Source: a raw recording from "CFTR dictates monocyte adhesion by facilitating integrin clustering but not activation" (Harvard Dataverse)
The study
The authors ask how CFTR, the channel mutated in cystic fibrosis, affects monocyte adhesion and the integrins involved. In flow chambers, they record monocytes with or without the chemokine CCL2 and with 0, 10 or 50 µM CFTR inhibitor.

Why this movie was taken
It is one of many fields recorded on three experiment days to compare these conditions; it was not chosen for what it shows. Here there is no CCL2 (inferred from the folder label) and 50 µM inhibitor (compound and timing not recorded). The paper describes a chamber coated with P-selectin and ICAM-1. Cell source for this assay, shear stress and time since perfusion began are unknown. Single panel, greyscale transmitted light with DIC-like relief; nothing is fluorescent and integrins are not labelled. The dark band at the bottom appears to be the channel wall. Flow is inferred to run right to left. 512 x 512 pixels, about 0.97 µm per pixel (inferred); 30 raw frames, 0.1 s apart (inferred), 0 to 2.9 s, without registration or shading correction. 'Adherence' is the assay name, not a description of each cell. So short a clip cannot show long-term behaviour.

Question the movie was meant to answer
How do monocytes treated with 50 µM CFTR inhibitor, without CCL2, behave on the coated surface under flow?

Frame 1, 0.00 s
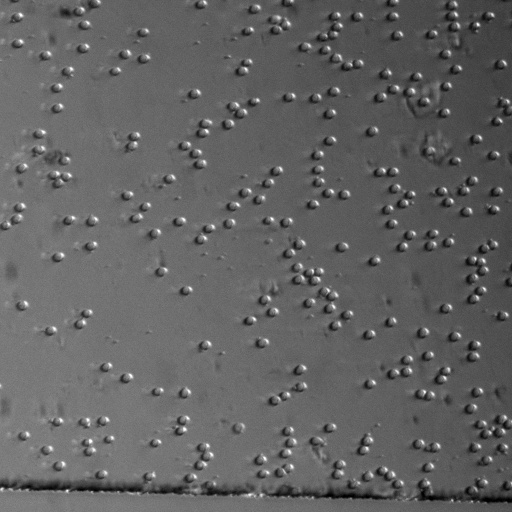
Monocytes carried by flow are being captured on a surface that imitates inflamed vessel wall. Normally, PSGL-1 on the monocyte forms brief bonds with P-selectin; as bonds break at the rear and form at the front, the cell rolls. Chemokine signalling, here CCL2 through CCR2, would then switch β2 integrins such as LFA-1 into a high-affinity state that grips ICAM-1 and stops the cell. Earlier work on cystic fibrosis monocytes linked CFTR loss to poor agonist-triggered integrin activation (PMC8699441). This field has inhibitor but no CCL2, so it probes mainly selectin-supported interaction and whatever basal integrin binding remains.

The surface already holds about 240 monocytes, so capture has happened despite the inhibitor. Nearly all are compact, round and about 11 µm across, with no obvious spreading or polarity, which suits rolling or recently arrested cells alike. Many sit in short strings and small clusters, perhaps because bound cells help catch followers, though crowding by chance could contribute. Their shared focus places them near the coated floor, while faint, blurred shapes may be cells or material at other depths. A single frame cannot separate rolling from firm arrest; displacement over the next seconds must do that.

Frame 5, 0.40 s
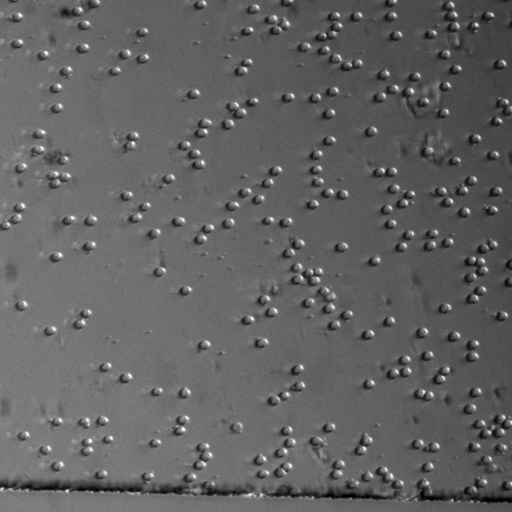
Most of the monocytes are rolling slowly rather than firmly arrested. They creep in one shared direction, matching the inferred flow, while specks stuck to the floor stay put, so stage drift cannot explain the movement. A typical cell advances only about 1 µm in 0.4 s, or roughly 2–3 µm/s. Free-flowing cells would normally travel much faster, so tethers are probably holding these cells back, most likely through turnover of PSGL-1–P-selectin bonds, although the molecules are not visible and cell rotation is not resolved.

The speeds differ between cells. Some barely move, while a few advance about 3–4 µm, and near the channel wall one monocyte pulls ahead of the neighbours in its string. That argues against the strings travelling as rigid aggregates and suggests that each cell has its own bond number and lifetime. The nearly still cells could have basal LFA-1–ICAM-1 binding or simply be in a pause between selectin bond failures. All remain round, with no visible spreading.

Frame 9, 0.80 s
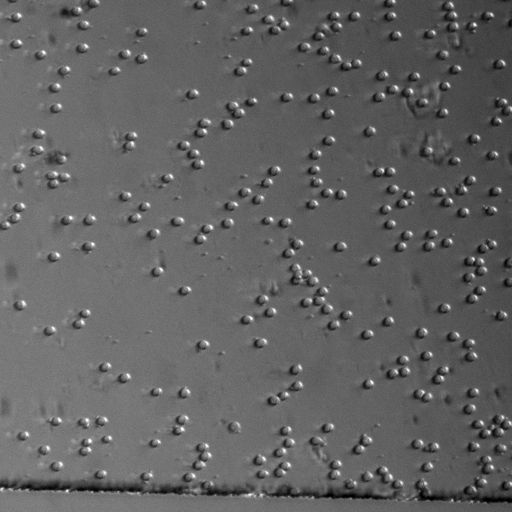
Most monocytes keep rolling at the same slow pace, about 1 µm in 0.4 s, but a few skip: they lurch downstream and are held again. In the diagonal string at mid-field, one monocyte covers about 8 µm in the first 0.1 s, slows beside its neighbours, and then creeps with them. In the cluster just downstream, at the head of the same string, a second monocyte jumps about 10 µm between 0.5 and 0.6 s, as the cell ahead moves in among its companions and partly overlaps them. Near the edge far from the channel wall, a third jumps about 9 µm diagonally in the last 0.1 s, around the cell it was touching.

Such jumps, at roughly 80–100 µm/s, probably mean that the last selectin tethers broke and flow carried the cell until new bonds formed. Contact with neighbours may also brake or steer it, through cell–cell PSGL-1–L-selectin bonds or simple obstruction. All three skips end against other cells, which modestly supports the idea that bound cells catch followers. Re-capture shows that adhesion remains possible with the inhibitor, but not whether integrins contribute.

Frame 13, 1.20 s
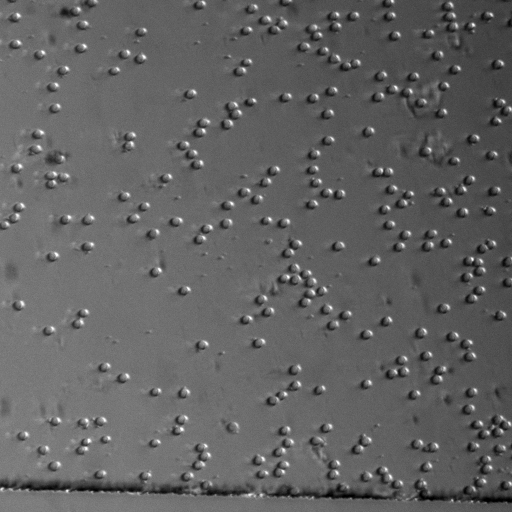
Rolling here can fail outright and be rescued within about 0.2 s. In the upstream part of the field, about 90 µm from the channel wall, one monocyte of a touching pair slides around its partner, breaks free after 0.9 s, leaves a motion streak at 1.0 s, and by 1.1 s sits roughly 100 µm downstream, where it only creeps by 1.2 s. The streak alone is about 75 µm long in a single 0.1 s frame, so the flight probably reached near-free-flow speed and its adhesive bonds must have broken almost completely. It settles on open surface, about 20 µm short of the next cell, so contact with a neighbour is not required for re-capture; fresh PSGL-1–P-selectin tethers are the likelier brake.

Shorter skips continue. In the mid-field cluster, the overlapped monocyte emerges ahead of its companions, and just upstream another slips diagonally about 8 µm between neighbours after 1.1 s, probably deflected around them. Most other monocytes still creep about 1 µm and stay round, so adhesion remains mostly reversible, as expected without CCL2; inhibitor effects need the controls.

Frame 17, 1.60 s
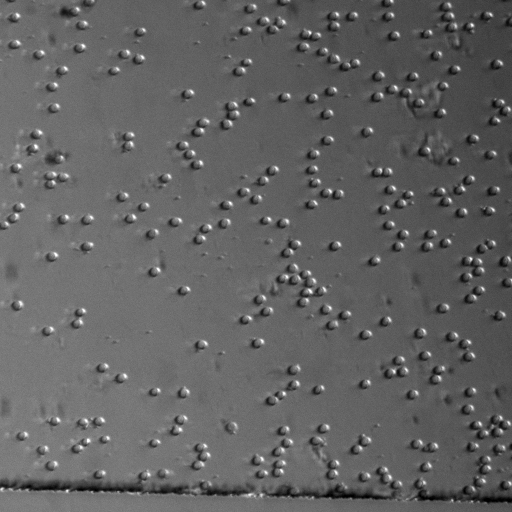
Slow rolling with occasional loss of hold continues, so tether failure and renewal look like a recurring feature of this adhesion rather than isolated accidents. Beside the channel wall, one monocyte slips about 23 µm downstream and is held by 1.6 s with some 7–8 µm of clear surface still between it and the next cell. This again favours new bonds with the coating, probably PSGL-1–P-selectin, over a neighbour acting as a stop.

Contact between cells can still redirect motion. In the cluster near the far edge of the field from the wall, one monocyte moves about 8 µm, as much sideways as downstream, and ends ahead of its neighbour at nearly the same centre-to-centre distance. A small knob on its surface passes from its rear to its front side on the way, so the cell itself probably turned, although a rear membrane tether swinging forward could look similar. It probably swung around that neighbour, through a cell–cell tether or simple steric deflection.

Most others advance about 1 µm, a few reach 3–4 µm, and some scarcely move. The slowest could hold basal LFA-1 bonds, but 0.4 s cannot distinguish arrest from a pause. Monocytes remain round.

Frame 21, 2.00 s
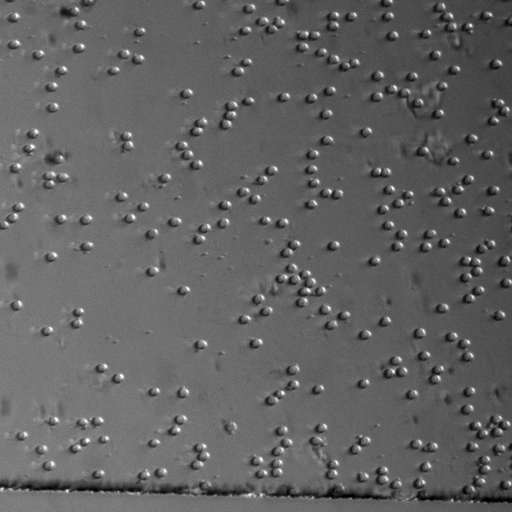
The rolling monocytes pass through a quieter spell, with no cell making the long skips seen earlier. Most still creep about 1 µm and a minority cover about 3 µm. The fastest I can follow, at the far edge from the channel wall, advances about 6 µm, but 4 µm of that comes in the first 0.1 s, roughly 40 µm/s; it then slows to ordinary creep. That looks like a partial release that its remaining or new bonds quickly checked. With roughly 240 cells in view, a pause in long skips is what randomly timed, uncommon tether failures would produce, so it need not mean that adhesion has strengthened.

Touching cells still move independently. In an isolated side-by-side pair toward the downstream end, one monocyte gains nearly 2 µm on the other, and beside the channel wall another slides about 4 µm past a nearly still neighbour. Any cell–cell bonds are therefore loose or absent, and each cell's own bonds to the coating, probably PSGL-1–P-selectin, seem to set its pace. The slowest cells remain round, so basal integrin arrest is still undecided.

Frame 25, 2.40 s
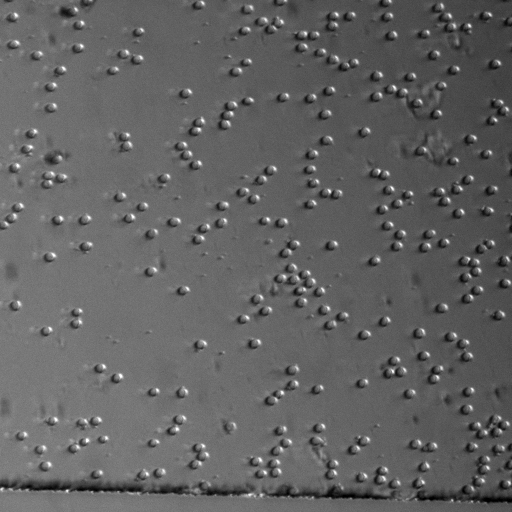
The monocytes keep rolling, and none that I can follow loses its hold for long. Most still creep about 1 µm, and the faster ones reach only 3–4 µm. That makes two intervals without long skips after about eight in the preceding 1.2 s. Several of those came from the same two crowded groups, where one cell's release can dislodge the next, so chance remains a fair explanation. Since the usual creep has barely slowed, nothing suggests that adhesion has strengthened generally.

Contact is steering some rollers. In a touching pair upstream of mid-field, the follower slides gradually about 2 µm sideways while keeping nearly the same distance from its leader, so it is probably being deflected around it. In the mid-field cluster, one monocyte advances about 4 µm away from its follower. A short strand trailing behind it is gone by 2.3 s, just as it takes its largest step, almost 2 µm. This would fit a membrane tether letting go; rolling neutrophils make such microjumps when a tether breaks (PMC4928115). Rotation hiding a surface knob is the alternative. A few round cells hardly move, leaving basal integrin arrest possible but unproven.

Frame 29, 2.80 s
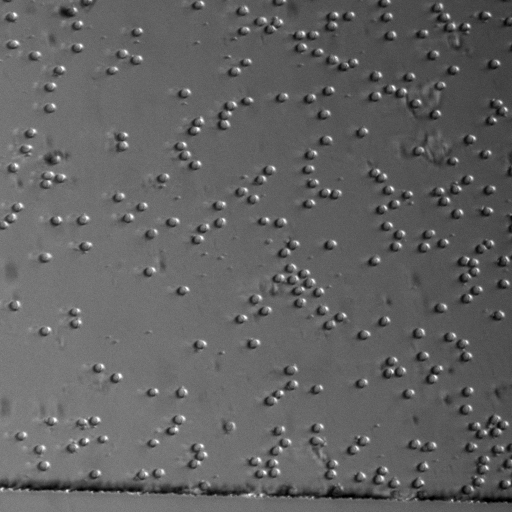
Slow rolling continues, and the abrupt slips I can follow are only partial. Toward the downstream end, an isolated monocyte creeps for 0.3 s, then advances about 3 µm in the next 0.1 s, roughly 30 µm/s. Near the edge far from the channel wall, another gains about 5 µm, most of it in the first 0.2 s. Each probably lost some PSGL-1–P-selectin bonds while others, or quickly formed new ones, kept it near the surface. A third moves nearly 4 µm without an abrupt step, so faster rolling does not require a sudden release.

This is a third interval without long skips, but the earlier ones were few and not independent, so the lull does not show that tether failure has become rarer. Typical creep remains about 1 µm, so broad strengthening is not evident.

Upstream of mid-field, one touching monocyte moves diagonally around its nearly still neighbour, again consistent with steric deflection. A few round cells scarcely move, but arrest remains unproven. Under inhibitor without CCL2, slow rolling dominates this clip; any inhibitor effect needs controls.

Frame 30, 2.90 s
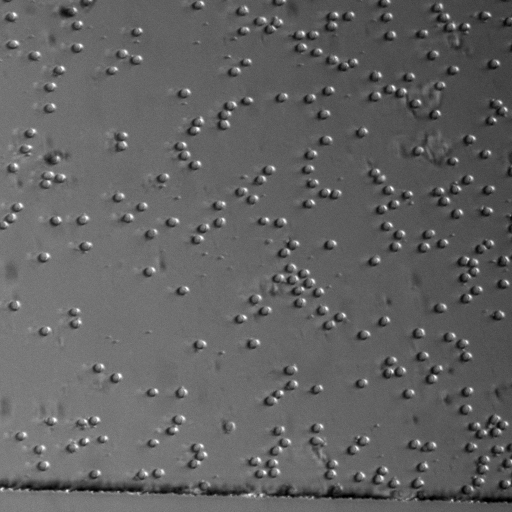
Slow rolling persists to the end of the clip, and the clearest movement is one monocyte working its way around another. In the touching pair upstream of mid-field, the moving cell swings about 1.5–2 µm downstream and sideways in 0.1 s, while its neighbour scarcely shifts and their centres stay about 8 µm apart. That is less than one cell diameter, and the moving cell looks softer, so it may be riding partly over its neighbour, though motion blur could also soften it. Steric deflection or loose PSGL-1–L-selectin bonds could guide this turn.

Most other monocytes advance well under 1 µm, as their earlier creep predicts, so this brief interval cannot reveal new arrest.

Overall, this field shows that inhibitor-treated monocytes without CCL2 can bind, slip and re-attach while staying round. Reversible selectin tethering probably dominates; what CFTR inhibition does to integrins needs the matched controls, particularly those with CCL2.

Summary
Monocytes on this surface are held mainly by adhesion that breaks and renews. PSGL-1 bonds with P-selectin are the likeliest basis, with ICAM-1 available to any active β2 integrin, but no molecule is visible. From 0 to 2.9 s most cells crept downstream by about 3–11 µm, typically 6 µm or 2 µm/s, past stuck specks that stayed put. That distance is under a third of an 11 µm cell's circumference, and rotation was hinted at in only one cell, whose surface knob passed from rear to front, so "rolling" is inferred mainly from the slow travel. Hold sometimes failed: three skips of about 8–10 µm occurred between 0.4 and 0.8 s, one monocyte flew about 100 µm at 0.9–1.1 s, and another slipped about 23 µm by 1.6 s. Both long slips ended clear of the next cell, so new bonds probably formed on the coating. From 1.6 s I followed no long skips, only partial slips of about 3–4 µm. Some cells worked around neighbours. A few barely moved, and all stayed round.

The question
Partly answered. With 50 µM inhibitor and no CCL2, roughly 240 monocytes are on the surface. Most creep slowly, a minority skip and are caught again, and only a handful are nearly stationary. Comparing 0.00, 1.60 and 2.90 s shows the creep and the still cells; the intervals from 0.80 to 1.60 s show release and re-capture. None visibly spreads. Two same-day fields with neither inhibitor nor CCL2 creep at the same speed, about 2 µm/s, so no inhibitor effect on creep is evident. In a same-day field with CCL2 and no inhibitor, about 80% of cells move less than 1 µm in 2.9 s, which is what chemokine-triggered arrest looks like here. These are single fields, with shear and perfusion time unknown; the test of the inhibitor is CCL2 with and without it. The clip cannot say whether its few still cells are integrin-arrested or pausing.

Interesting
First, touching monocytes can differ sharply. In one pair near the edge of the field far from the channel wall, one cell moves under 1 µm in 2.9 s while its neighbour creeps about 7 µm. At similar local flow, this suggests different bonds, perhaps LFA-1 holding; P-selectin alone can locally activate β2 integrins in neutrophils (PMC9692129). A coating patch or long pause is possible. The difference is clear, the cause uncertain. Test with LFA-1 blockade, P-selectin-only coating and longer recording.

Second, long skips all fall between 0.4 and 1.6 s, but most come from two crowded groups, where one release may dislodge the next. A same-day field without inhibitor shows a skip after 2 s, so I read the timing as probably chance. Linked release is the better lead. Test with automated tracking over minutes, comparing isolated and touching cells.

Third, a released monocyte was braked on open surface within about 0.2 s. Abundant PSGL-1 and dense P-selectin could explain this; membrane tethers might help. I am confident of the re-capture, not the mechanism. Test with PSGL-1 blockade, graded P-selectin density and high-speed membrane imaging.

